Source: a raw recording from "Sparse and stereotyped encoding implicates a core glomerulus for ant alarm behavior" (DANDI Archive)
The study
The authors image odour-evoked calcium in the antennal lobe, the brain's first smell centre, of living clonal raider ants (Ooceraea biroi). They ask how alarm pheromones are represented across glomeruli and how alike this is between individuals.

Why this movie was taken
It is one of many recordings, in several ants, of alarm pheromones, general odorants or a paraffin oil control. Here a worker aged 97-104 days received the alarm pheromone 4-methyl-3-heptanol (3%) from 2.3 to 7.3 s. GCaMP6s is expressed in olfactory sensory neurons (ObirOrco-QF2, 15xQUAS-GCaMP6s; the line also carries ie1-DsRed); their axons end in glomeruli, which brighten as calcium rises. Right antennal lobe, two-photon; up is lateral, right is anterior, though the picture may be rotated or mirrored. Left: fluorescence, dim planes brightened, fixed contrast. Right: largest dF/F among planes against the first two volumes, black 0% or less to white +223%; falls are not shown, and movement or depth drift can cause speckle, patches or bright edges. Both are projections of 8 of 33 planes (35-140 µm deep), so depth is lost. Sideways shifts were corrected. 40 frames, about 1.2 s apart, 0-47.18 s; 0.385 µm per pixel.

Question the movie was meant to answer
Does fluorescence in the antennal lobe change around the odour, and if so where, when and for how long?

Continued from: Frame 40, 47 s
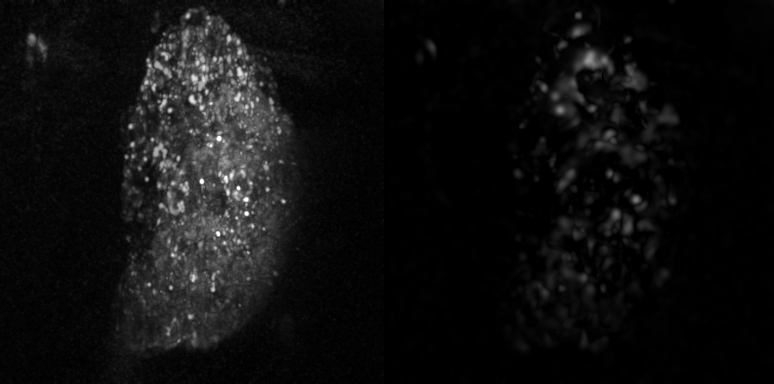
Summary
Olfactory sensory neurons carry odour information from the antenna to glomeruli, where an odorant opening receptor-Orco channels raises terminal calcium, which GCaMP6s reports. The lobe was quiet at 0 s. 4-methyl-3-heptanol arrived at 2.3 s, but early patches were mostly tissue movement. From about 5 to 8 s, while odour was on or just after, signals appeared at a few sites: a smaller neighbour, a compact spot and then a ring about 10 µm across beside the probably anterior bright cluster, and a glomerulus at the probably medial end. Spot and ring probably belong to one glomerulus. The ring kept building after the odour, peaked at 14-17 s at about +160% dF/F, and then cleared slowly; the medial-end site peaked at the same time and faded sooner. Most of the lobe stayed quiet. The brain shifted and probably tilted repeatedly, at 2 s and most obviously at 15, 25, 38, 42 and 46-47 s, when the same lateral arc appeared without new odour. The movie ended in a displaced state.

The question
Yes, at a few sites. Fluorescence rises after odour onset beside the anterior cluster and at the medial end, from about 6 to 8 s. Movement does not explain it: the tissue section at 14-17 s resembles the one at 2 s, when the ring was only about +30%, the spot and medial-end glomerulus were near zero and the lateral arc was equally strong. In such matched sections the ring falls to about half by 34-36 s, some 27 seconds after odour offset, and is near its 2 s level by 45 s; the medial-end glomerulus halves by about 22 s and is only a trace by 45 s. The main spot was clipped until about 24 s and later came and went with a fluorescent punctum, so its end cannot be timed. The lateral arc is not a response. The ring and medial-end sites also brightened in two other trials of this ant, one with the same alcohol and one with 4-methyl-3-hexanol, so they are repeatable alarm-pheromone responders. Without an oil control, odour specificity is still unproven.

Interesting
1. The ring-shaped signals suggest that sensory terminals are concentrated in the glomerular rim, leaving the core to other neurites, as in hornets, where sensory axons form claws in the outer rim (PMC5469875). I am fairly sure for both sites: fluorescence shows the medial outline here and a complete ring at the anterior site in the hexanol trial. Synaptic and projection-neuron labelling with single-plane imaging would test it.

2. Calcium builds for seconds after the odour and takes about half a minute to fall by half. In carpenter ants, projection-neuron responses to 1 s odours mostly returned to baseline within several seconds (PMC2841603), so lingering pheromone or continued receptor firing is likely, and could prolong alarm. I am confident of the persistence but unsure of the cause. Antennal recordings with a photoionisation detector, and fast odour washout, would separate these.

3. Brain movement begins around odour onset and recurs. The same arc appeared in the same volume in a repeat trial of this ant, so onset may be stimulus-locked. It could reflect alarm-evoked muscle activity, since this alcohol alone causes alarm behaviour (PMC9941220), or an air-flow artefact; ordinary haemolymph pumping would be less tied to onset. I am unsure, because the baseline is only two volumes. Longer baselines, oil trials, filming of the body and depth tracking with the line's DsRed, if it labels suitable tissue, would test this.

